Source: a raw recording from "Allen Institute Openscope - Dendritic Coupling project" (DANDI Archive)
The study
The collection was made to test predictive-coding ideas, asking whether coupling between apical dendrites and somata of visual cortical pyramidal neurons depends on how well visual input matches predictions. Mice were habituated to Gabor sequences and natural movies, whose patterns were violated in later sessions.

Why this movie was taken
It is one excerpt of many, not chosen for its content. Awake head-fixed female mouse (Rbp4-Cre;Camk2a-tTA;Ai93, 98 days), free to run, V1; two-photon GCaMP6f in layer 5 pyramidal neurons, brighter when calcium rises. Two simultaneous planes: left, nominally 10 µm deep, aimed at apical dendrites; right, 341 µm, aimed at cell bodies. Bright cells may ghost at the same spot in the other panel. 160 frames, 0 to 50.18 s, about 0.32 s each (three 9.5 Hz raw frames averaged, so fast events are blurred). Motion-corrected and denoised by the authors; fixed contrast per panel, set separately; scale not recorded. Movies, blank screen between: 'Touch of Evil' reversed then forward 0.7-9.7 s, forward 10.7-19.7, reversed 20.7-29.7; 'worms' reversed then forward 30.7-39.8; 'flower' forward 40.8-49.8. Running averaged 1-3 cm/s in 2.5 s bins covering 10-15, 17.5-20 and 40-45 s, otherwise 0.

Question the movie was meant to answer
Where and when does calcium signal change in each plane, and is any change related between planes, to the movies or to running?

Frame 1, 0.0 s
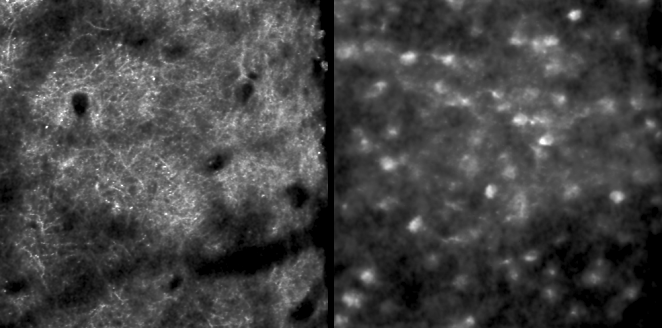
Layer 5 pyramidal neurons are filmed here at two ends of the cell. Their somata collect basal and local input and fire the output spikes, while each apical trunk climbs to layer 1 and branches into a tuft that receives long-range feedback. In other work, back-propagating spikes carry calcium up into the tuft, and dendritic calcium spikes can drive somatic bursts. The experiment asks whether that coupling shifts when familiar movies are violated, for example by reversal.

In the superficial plane, GCaMP6f fills a dense mesh of fine dendrites and bright puncta, some of which may be spines or branches crossing the plane. The round unlabelled holes are probably penetrating vessels, and the long dark band a surface vessel. Blood in that vessel probably absorbs light, which could explain why the deep plane is dim beneath it. In the deep plane, scattered compact somata stand out from hazy neuropil, a few with a short process attached.

The mouse is still and the first movie has not started, so this is a pre-stimulus baseline. A few somata are much brighter than the rest, but one frame cannot separate recent spiking from high indicator expression. Nor can it show which tuft belongs to which soma.

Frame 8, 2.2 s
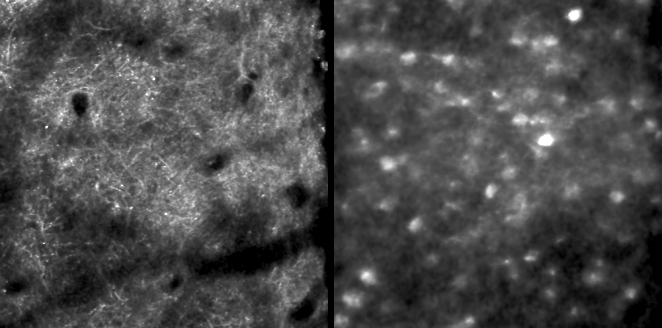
A few individual layer 5 neurons take up calcium at different times, as expected from sparse spiking rather than a population volley at movie onset. One soma deep to the vessel-shadowed region begins to brighten by 0.3 s, is bright at 0.6-0.9 s and fades over the next second. Its rise starts before the reversed clip begins at 0.7 s, so it is probably at least partly spontaneous. A second soma, in the better-lit tissue above the shadow, stays nearly flat until 1.6 s, then brightens sharply by 1.9 s and stays there at 2.2 s, probably from a spike burst. A third, near the upper edge and already raised at 0.0 s, rises again with it at 1.9 s and peaks at 2.2 s. Both follow movie onset by over a second, so they could be driven by particular scenes, but one occurrence cannot show that.

In the superficial plane, a short dendritic spot beside the central vessel lights up in step with these two somata, at 1.9-2.2 s. It could be a piece of one cell's tuft or trunk reached by a back-propagating burst, but one coincidence with two active cells cannot assign it. The lower-left arbor is only slightly brighter. The mouse is still, so running cannot explain these events.

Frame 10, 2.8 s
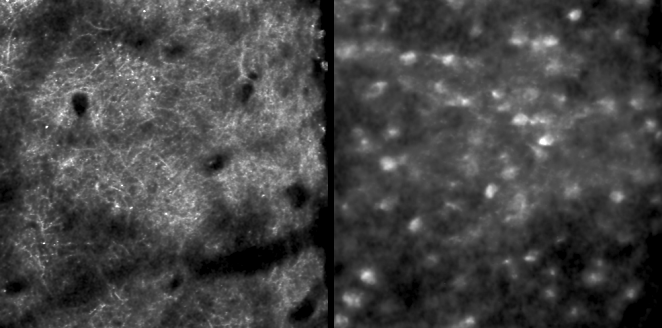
The two somata that fired at about 2 s are now clearing calcium, and no other cell visibly takes over. The soma above the shadowed region and the one near the upper edge both lose much of their added GCaMP6f signal by 2.5 s and fade further by 2.8 s, though neither has clearly gone dark. A fall that starts within one averaged frame of the peak suggests that each burst was brief and spiking has stopped or dropped sharply. Pumps and exchangers are probably removing the calcium while the indicator unbinds, so the fading partly reflects GCaMP6f's own kinetics rather than continued firing.

The superficial spot beside the central vessel recovers sooner: most of its rise is gone by 2.5 s and nearly all by 2.8 s. In other layer 5 cells, dendritic transients also rise and decay faster than somatic ones [PMC6974354], so this order fits a shared event without proving one. The other bright somata hold steady, so their brightness may owe more to resting signal or expression than to recent spikes. The reversed clip is still playing and the mouse is still, so neither movie offset nor a running change explains the decline.

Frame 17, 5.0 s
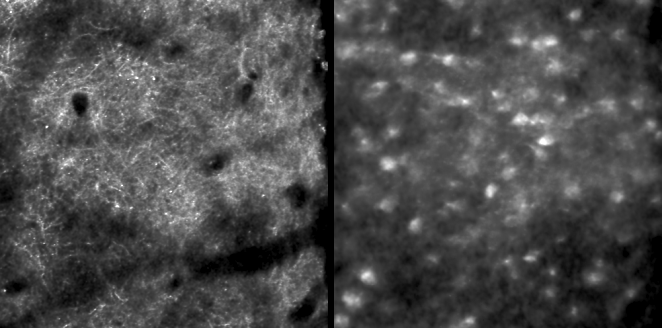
The layer 5 population stays quiet as the first clip plays on, and the main process is the last recovery from the earlier bursts. The upper-edge soma and the compact central soma that fired together at about 2 s keep dimming until about 4 s. The steep early drop followed by this shallow tail fits calcium extrusion and buffering plus slow GCaMP6f unbinding, without a second large burst, though isolated spikes could go undetected.

By 4.7-5.0 s the central soma and a soma in the upper-left corner brighten modestly, while the superficial mesh as a whole becomes slightly brighter. A few spikes in those cells, or a small rise in background neuropil, could each explain this, and the change is too small to call a response. The other bright somata hold nearly constant for over two seconds, which strengthens the case that resting signal or expression sets much of their brightness. No tuft branch shows a distinct transient. With the mouse still, continuing visual input alone evokes no obvious population-wide response in either plane, and so this interval cannot test soma-tuft coupling.

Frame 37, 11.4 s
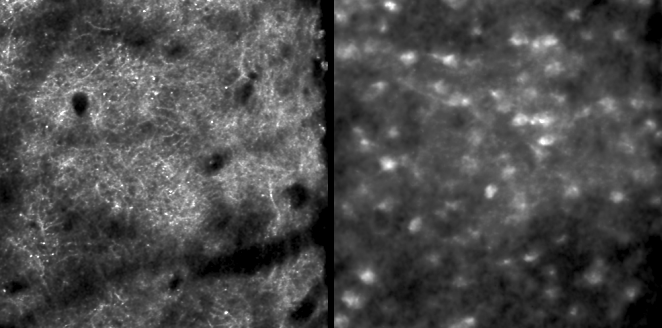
Layer 5 stays mostly quiet through the rest of the first clip, which by its end is running forward, and then several cells fire around the blank and the start of the next forward clip. At 6.9 s an upper-right soma brightens briefly. At 9.5-9.8 s the soma near the dark lower-right corner, the same one that fired in the first second, brightens sharply and is clearing by 10.4 s. An upper-edge soma emerges by 10.4 s and saturates the display at 11.0-11.4 s, probably from sustained spiking. Its rise begins before the forward clip (10.7 s), so that clip did not start it; running, movie offset or spontaneous activity could have. Part of the central pair and an upper-central soma brighten briefly at 11.0 s.

In the superficial plane, no branch flares with those bursts. At 11.4 s, however, a dendrite beside the right-hand vessel and a branch beyond the large dark vessel light up in the same frame, after the somatic rises began. Their neighbours hold steady, so calcium entry into tuft branches explains this better than a change of focus. Most bright somata are unchanged, which argues against a strong population-wide running response. Nothing yet links an active soma to these branches.

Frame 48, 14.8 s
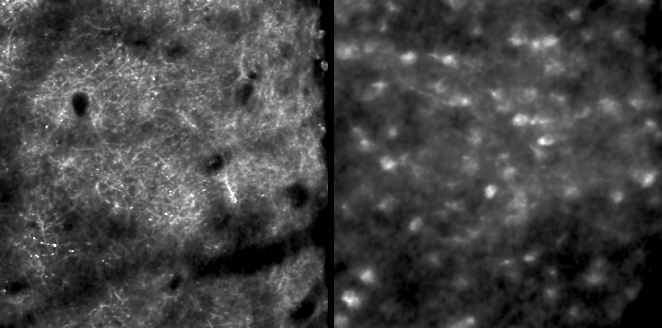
Distinct sets of dendrites and somata take up calcium in separate, brief episodes while the forward clip plays, with no population-wide response. The dendrite beside the right-hand vessel and several branches beyond the large dark vessel peak together at 11.7 s and are gone by 12.3 s, as expected if one tuft fires as a unit.

At 12.0 s a second set lights up: a long oblique branch beside the central vessel and thick short branches in the lower central mesh. A narrow element at the shadow's margin in the deep plane brightens in the same frame. All have lost nearly all of their rise by 12.6 s, the deep element a little more slowly. A back-propagating burst or dendritic spike in one neuron could join them, and shared input could look the same. Their different positions argue against ghosting.

By 14.8 s, a short, thick segment below the central vessel flashes alone, while puncta of the lower-left arbor brighten more gradually. A far-right soma (from 13.6 s) and a lower-left soma (from 14.2 s) rise beforehand, an order that fits soma-to-tuft spread, but nothing shows they belong to the same cells. Running spans the interval, yet the staggered timing argues against one shared drive.

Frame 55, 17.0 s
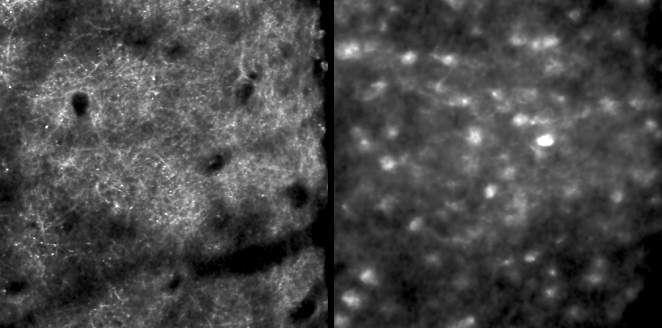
Dendritic and somatic calcium rises occur at different times here. The segment beside the central vessel loses nearly all its signal by 15.1 s, while lower-left arbor puncta stay bright to about 15.8 s before fading, so these dendrites carry separate events. At 15.5 s, branches beyond the right-hand vessel light up and are gone by 15.8 s, probably a brief spike or backpropagated burst. The neighbouring mesh persists, although small axial movement near the end of running is not excluded. The far-right and lower-left somata also dim.

At 17.0 s, an already bright central soma and a dimmer neighbour brighten sharply within one averaged frame, probably from near-coincident spike bursts; a far-left soma rises too. No superficial dendrite brightens with them. The recorded 15-17.5 s bin is stationary, so running need not drive these bursts; a shared scene or local input could.

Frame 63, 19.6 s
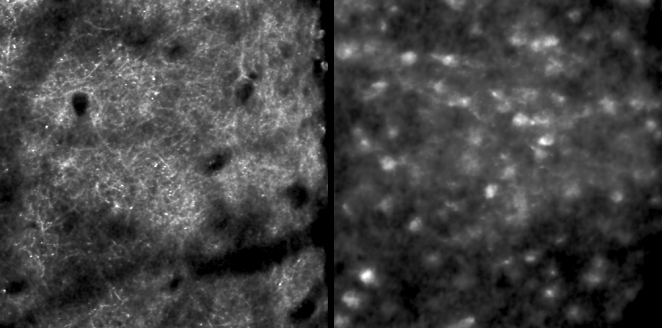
A lower-left soma fires the strongest event so far, probably an intense spike burst. It looks near baseline at 17.4 s, saturates the display at 18.0 s and then fades, still slightly raised at 19.6 s. That decline fits calcium clearance plus GCaMP6f unbinding, though clipping hides the true peak.

Dendrites and deep cells are active together in two other places. Branches in the lower central mesh brighten at 17.4 s and peak at 17.7 s, in step with two somata at the right of the shadowed tissue, and all are falling by 18.3 s. Right-edge branches then flare at 18.3-18.6 s, while an upper-right soma rises. At 18.6-18.9 s the long oblique branch beside the central vessel and the thick lower branches light up again, and so does the narrow element at the shadow's margin, just as at 12.0 s. By 19.3 s the branches are nearly dark and the element is fading. This repeat makes chance less likely and suggests that these branches and the element belong to one neuron, although repeated shared input is possible and the frames cannot show which end leads. The mouse runs in the 17.5-20 s bin, yet activity remains staggered; running or film content could still contribute.

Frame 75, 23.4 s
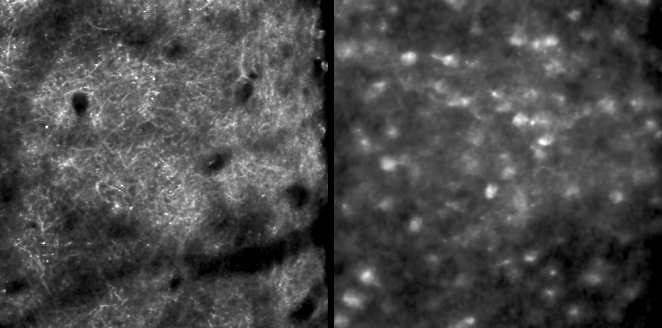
Layer 5 is mostly recovering, broken by one short cluster of separate calcium rises. The lower-left soma, still raised at 19.6 s, is back near its pre-burst level by about 20.2 s, roughly two seconds after its peak, as expected from calcium clearance plus slow indicator unbinding, and it does not fire another burst of that size. An upper-edge soma flashes briefly at 20.2 s, during the blank. The reversed clip starts at 20.7 s with no population volley in either plane.

At 22.1 s, a soma in the upper-edge cluster and a small one near the dark lower-right corner brighten, probably from brief spiking, and both are much dimmer by 22.7 s. A punctum at the left margin of the superficial plane is already lit at 21.8 s, peaks at 22.1 s and then disappears. Near-coincidence could reflect a shared scene or chance, but these sites lie far apart and nothing shows they belong to one cell.

By 23.4 s the superficial mesh is otherwise near its resting pattern, with no branch flaring as those at 17.4-18.9 s did. The mouse is recorded as still from 20 s, so these later events do not require running.

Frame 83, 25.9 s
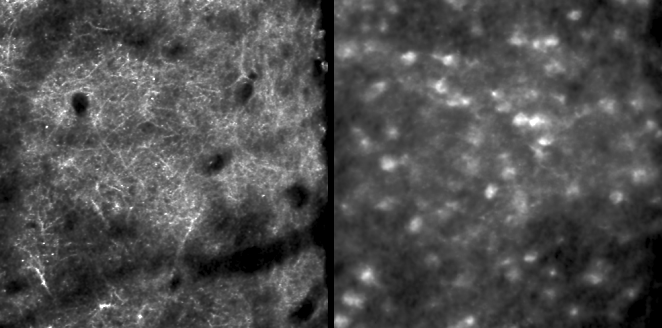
The closest temporal match so far between the two planes in a whole arbor occurs here. Branches of an upper central arbor and the central soma pair, mainly its right-hand member, begin brightening by 24.3 s and saturate the display together at 24.6 s. The branches are mostly dim by 25.2 s, while the pair is still raised, as expected because layer 5 dendrites clear calcium faster than somata [PMC6974354]. Back-propagating bursts or a dendritic spike driving somatic firing could explain this, but 0.3 s frames cannot order them. Ghosting is unlikely because the branches differ from the somata in shape and position. An upper-right soma also peaks at 24.6 s, but in a recording of this field three days earlier an arbor of the same shape fired with the central pair too, which favours the pair.

At 25.6-25.9 s, well-separated segments in the lower-left arbor, near the lower edge and above the large vessel rise and fall together, so one tuft has probably fired as a unit. Only modest rises accompany them, in an upper-left and a far-right soma; the tuft's own soma may be out of plane. The mouse is still and the reversed clip continues, so running need not drive these events.

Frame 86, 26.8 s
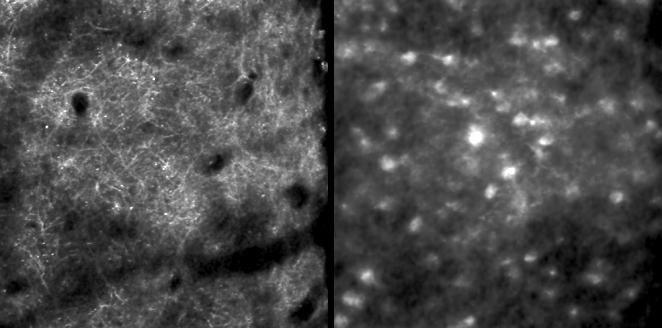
Two previously dim central layer 5 somata now take up calcium, probably from near-coincident spike bursts. Both are flat at 26.2 s and jump at 26.5 s. The lower one peaks there and is already dimming at 26.8 s, while the upper one, barely distinct from neuropil before, keeps rising to saturate the display, suggesting longer or later spiking.

The dendritic segments that flared at 25.9 s have lost most of their signal by 26.2 s, before these somata rise, which weakens any direct link between the two episodes. At 26.5 s, however, a small dendritic cluster beside the central vessel, a short branch beyond it and an upper spot brighten, then mostly dim by 26.8 s. This could be backpropagation or shared input. The cluster lies almost over the lower soma, so ghosting is possible, although the brighter upper soma shows no obvious counterpart. The central pair keeps recovering. The mouse is still during the reversed clip, so running is not required.

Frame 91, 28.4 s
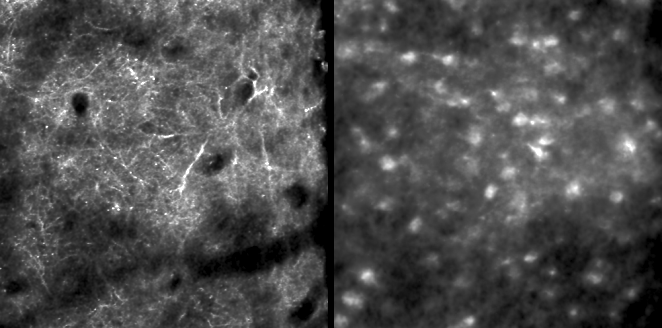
A widespread dendritic calcium event now fills many superficial branches at once, larger than the earlier flashes. By 27.8 s a faint trace appears beside the central vessel. At 28.1 s a thick segment on the vessel's other flank from the one that flashed at 14.8 s, a branch to its left and branches around the right-hand vessel are bright, and they remain so at 28.4 s. Several point back toward a common area and all rise together, so this is probably one neuron's tuft engaged by a dendritic spike or back-propagating burst, although overlapping cells remain possible.

In the deep plane, a far-right soma rises steeply in the same frame, 28.1 s, and follows the branches most closely. In a recording of this field three days earlier, apparently the same branches and soma fired together, which makes it the better partner. A central soma with a short process also rises at 28.1 s but gains as much again at 28.4 s, when a lower-right soma joins. It lies roughly beneath the converging branches, and its different orientation argues against ghosting. No trunk confirms either match, and averaged frames cannot show which end leads.

Meanwhile the 26.5 s pair recovers, and an upper-right soma peaks briefly at 27.5 s without a clear dendritic counterpart. The mouse is still and the reversed clip continues.

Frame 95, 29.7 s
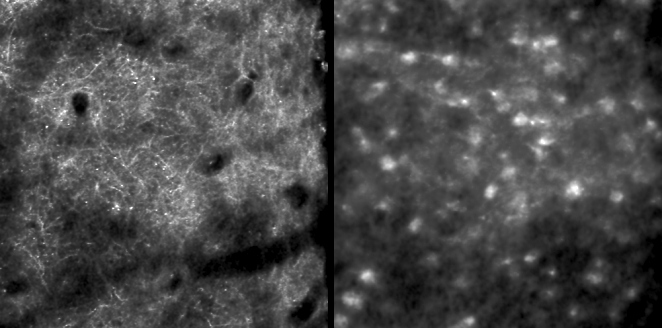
The widespread dendritic event shuts down quickly while a second set of branches and one soma fire. By 28.7 s the branches around the right-hand vessel and the one left of the thick segment have lost most of their signal. The thick segment is much dimmer, with its lower end lingering to 29.0 s. The far-right soma and the central soma with the process dim over the same frame, then fade more slowly. This shared timing keeps a common burst or dendritic spike plausible for one of them, though synchronous input to separate cells would look the same.

The lower-right soma and a thin oblique branch in the lower central mesh rise clearly in the same frame, 28.4 s, and peak together at 28.7 s. Fragments farther along the same line and toward the upper left join them, so a long stretch of tuft is active. The fibre breaks into fading beads by 29.0 s and is nearly dark by 29.7 s, while the soma stays bright much longer, as expected if dendrites clear calcium faster than somata. Back-propagation or a dendritic spike could link them, but the branch lies well to one side, no trunk joins them and the order is unresolved. The mouse is still and the reversed clip is only now ending, so neither running nor clip offset explains these changes.

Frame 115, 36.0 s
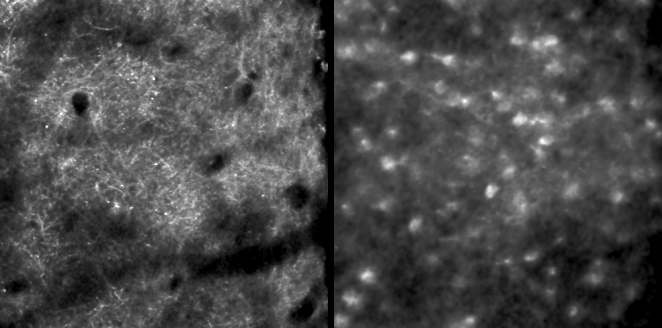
Layer 5 returns to a quiet state as the 'worms' clip begins, interrupted by one strong somatic burst and a few small events. The lower-right soma that fired from 28.4 s keeps clearing calcium, losing much of its signal by 31.9 s and nearing its surroundings by 32.8 s. This long tail probably combines extrusion of a large calcium load with slow GCaMP6f unbinding.

An upper-central soma, only a small bright spot at 30.6 s, lights up across its whole body at 31.9 s and is back near its earlier level by 32.8 s, probably after a short burst. It fires within about 1.2 s of the reversed clip starting (30.7 s), so a scene could have driven it, but its neighbours stay flat and one event cannot separate this from spontaneous spiking.

At 34.1 s a curved dendrite near the upper edge of the superficial plane flashes for about one frame while part of the central pair brightens briefly. That dendrite stayed dark when the same pair fired hard at 24.6 s, so it is a poor match and the coincidence may be chance. A small soma near the lower edge fires at 35.3-35.7 s. The mouse is still, and changing the movie evokes no population volley in either plane.

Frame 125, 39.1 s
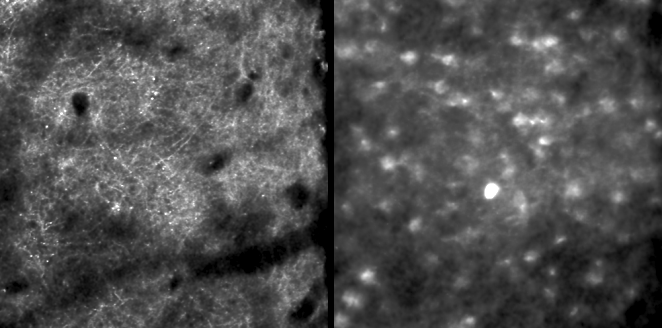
One central layer 5 soma fires the only strong burst here, after more than two seconds of quiet in both planes. It holds nearly steady through 38.2 s, jumps to saturate the display by 38.5 s and is still saturated at 39.1 s, suggesting sustained or repeated spiking rather than one short burst. Its immediate neighbours barely change, so the forward 'worms' clip evokes no volley, although a scene could have driven this cell.

The superficial branches show no clear change at that onset, but weaker rises then build in two linked groups. From 38.5 to 39.1 s the long oblique branch beside the central vessel and the narrow deep element that fired with it before brighten gradually together. By 39.1 s the thin oblique branch of the lower central mesh and the lower-right soma, which peaked together at 28.7 s, also begin to rise. Puncta of the lower-left arbor are slightly brighter too. A rise shared by the same far-apart dendritic and deep structures is hard to get from a focus shift, so calcium entry is the better reading, probably from a few spikes in each cell. Running is recorded only from 40 s, in coarse bins, so earlier body movement or arousal could contribute.

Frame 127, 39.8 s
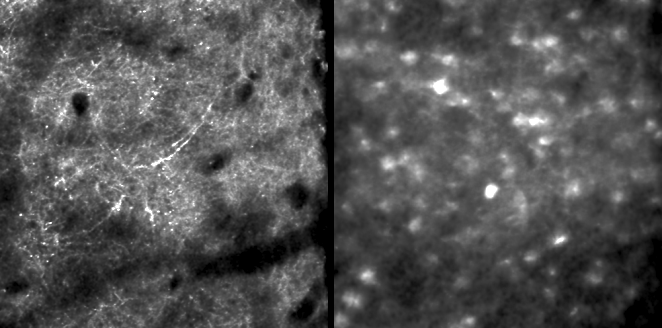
Two groups that had already fired across both planes do so again, one after the other. At 39.4 s the lower-right soma and the thin oblique branch of the lower central mesh peak together, as they did at 28.7 s, and both are dimmer by 39.8 s. At 39.8 s the long oblique branch beside the central vessel saturates the display with the thick short branches of the lower central mesh, while the narrow element at the shadow's margin brightens sharply in the same frame. These are the same structures that fired together at 12.0 and 18.6-18.9 s. Repeats of each group favour true pairing within one neuron over chance, with a back-propagating burst or dendritic spike as the likely link, though recurring shared input remains possible.

Other cells are active in the same frame: an upper-left soma, part of the central pair and left-hand branches all brighten, so the event is wider than one neuron. The soma that fired at 38.5 s is starting to clear; its lead of over a second makes it a poor match for the branches. The clip is just ending and running is recorded only from 40 s, so movement onset or arousal remains a possible contributor.

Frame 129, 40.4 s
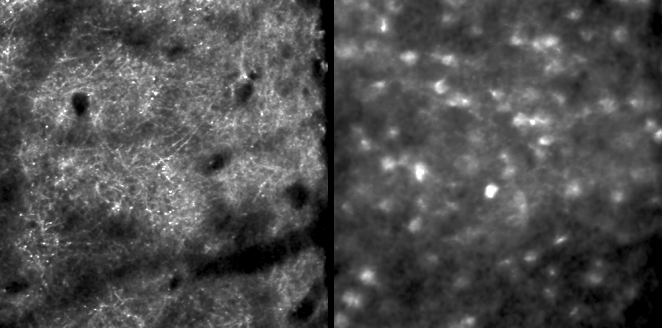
The cells and branches that flared together at 39.8 s are now clearing calcium, while activity moves to the left side of both planes. The long oblique branch beside the central vessel is dimmer by 40.1 s, and by 40.4 s little but a thin remnant is left. The thick branches in the lower central mesh fade similarly. The upper-left soma, the central pair and the element at the shadow's margin decline over the same frames, as a shared burst or shared input would allow.

Left-hand branches, already bright at 39.8 s, peak at 40.1 s, and puncta of the lower-left arbor peak with them. Two left-central somata rise at the same time. The lower one peaks at 40.1 s and falls with the branches, which makes it the closer match; the upper one keeps rising to saturate the display at 40.4 s, when somata near the upper and far-right edges also light up. A back-propagating burst, dendritic spike or shared input could join the lower soma to the branches, but one episode cannot choose. The screen is blank and running is recorded from 40 s, so clip offset, running or spontaneous activity could contribute. The soma that fired at 38.5 s remains saturated, hiding how far it has recovered.

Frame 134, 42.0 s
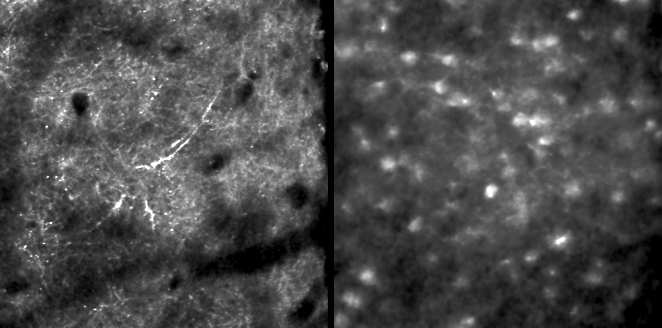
The same dendritic branches and the same deep element fire together for the fourth time, the strongest evidence so far for a real link between planes. At 42.0 s the long oblique branch beside the central vessel and two thick branches in the lower central mesh saturate the display, while the elongated element at the shadow's margin brightens sharply in the same frame, as at 12.0, 18.6-18.9 and 39.8 s. The upper-left soma and central pair, also active at 39.8 s, rise only slightly now, which makes them weaker candidates. These branches and the element may be one neuron's tuft and its soma or trunk, engaged by a back-propagating burst or dendritic spike, though repeated shared input is possible and the order is unresolved. Their different positions and shapes argue against ghosting.

Earlier, upper-left and upper-right somata peak at 40.7-41.0 s and then fade. Dendrites fire at the same time: a segment of the lower-left arbor flares at 40.7 s and fades slowly from 41.0 s, while a short right-hand branch and one at the lower edge flash at 40.7 s. Nothing assigns them to either soma. The upper-left rise starts before the 'flower' clip (40.8 s). Running spans everything here, so it cannot explain this selective recurrence alone.

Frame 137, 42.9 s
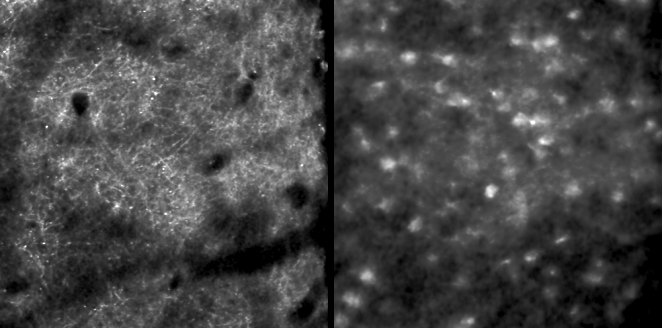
The tuft branches and the deep element that fired together at 42.0 s now clear calcium, and no other site fires in their place. The long oblique branch beside the central vessel has lost much of its GCaMP6f signal by 42.3 s. Only a beaded remnant is left at 42.6 s, and the two thick lower branches fade over the same frames. The element at the shadow's margin is still very bright at 42.3 s and about half recovered at 42.6 s, then shrinks to a thin streak and is dim by 42.9 s. Clipping may add to this lag, but the element also trailed the branches slightly at 12.0 s, when it was not saturated. A slower fall suits a thicker compartment, since layer 5 somata have slower calcium transients than dendrites [PMC6974354].

Its narrow shape still suggests an apical trunk cut obliquely, but a slender or partly out-of-focus cell body fits as well. The central soma that burst at 38.5 s is only now nearing its earlier level. The near-matched shutdown supports a common event, but not its direction. An upper soma with a short process also dims over these frames and remains a weaker partner. The 'flower' clip and running both continue, so neither ending explains the decline.

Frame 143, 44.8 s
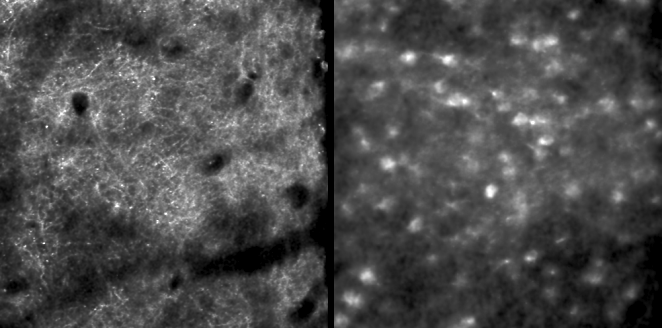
Layer 5 goes quiet again, with both planes near their resting pattern for almost two seconds while the 'flower' clip and recorded running continue. The last trace of the 42.0 s event disappears. The beaded remnant of the oblique branch beside the central vessel merges into the mesh, and the thin element at the shadow's margin sinks to a faint streak, as expected if extrusion and GCaMP6f unbinding finish without another burst. The central pair also dims a little, mainly its right-hand member.

The compact central soma stays bright throughout, so resting calcium, high expression or steady firing could hold it there. By 44.8 s an upper-left soma and an elongated upper-central one are modestly brighter, perhaps from a few spikes, and no tuft branch flares with them. These rises are small and appear mainly in the last frame, so a slight focus change is also possible. Running and film together clearly do not suffice to re-engage the branches that fired at 39.8 and 42.0 s.

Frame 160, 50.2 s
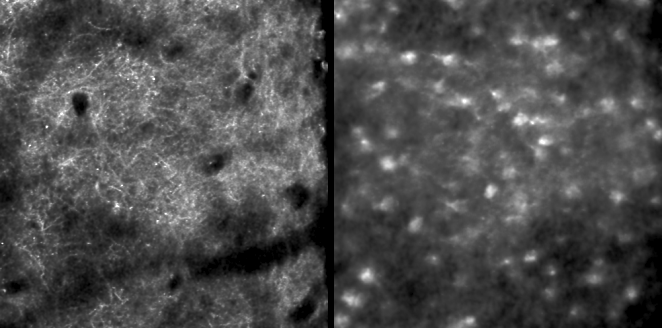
Individual layer 5 somata fire one after another as the 'flower' clip finishes, and one of them again does so with its dendrites. At 45.1-45.4 s left-hand tuft branches brighten together with the lower of the two left-central somata, the same combination as at 40.1 s; the branches peak one frame before the soma, too small a lead to order them with these averaged frames. The upper left-central soma stays flat this time, so the lower one is the better match. A small far-left soma also rises.

A soma within the shadowed region is bright at 45.8 s, an upper-right soma at 46.7 s, and the soma near the dark lower-right corner from 48.0 s, saturating the display at 48.3 s and losing much of its rise by 49.2 s. A branch near the lower edge and one near the right-hand vessel flash at 48.0 s. The lower-right corner soma fired at 0.6-0.9 and 9.8 s without them, so they are weak partners. A small far-right soma brightens at 50.2 s, just after the clip ends, but one frame cannot tie it to offset.

Recorded running is zero after 45 s, so these events do not require it. Across the movie, sparse, staggered activity dominates; the four repeats of the oblique branches with the deep element remain the best evidence here for a link between planes.

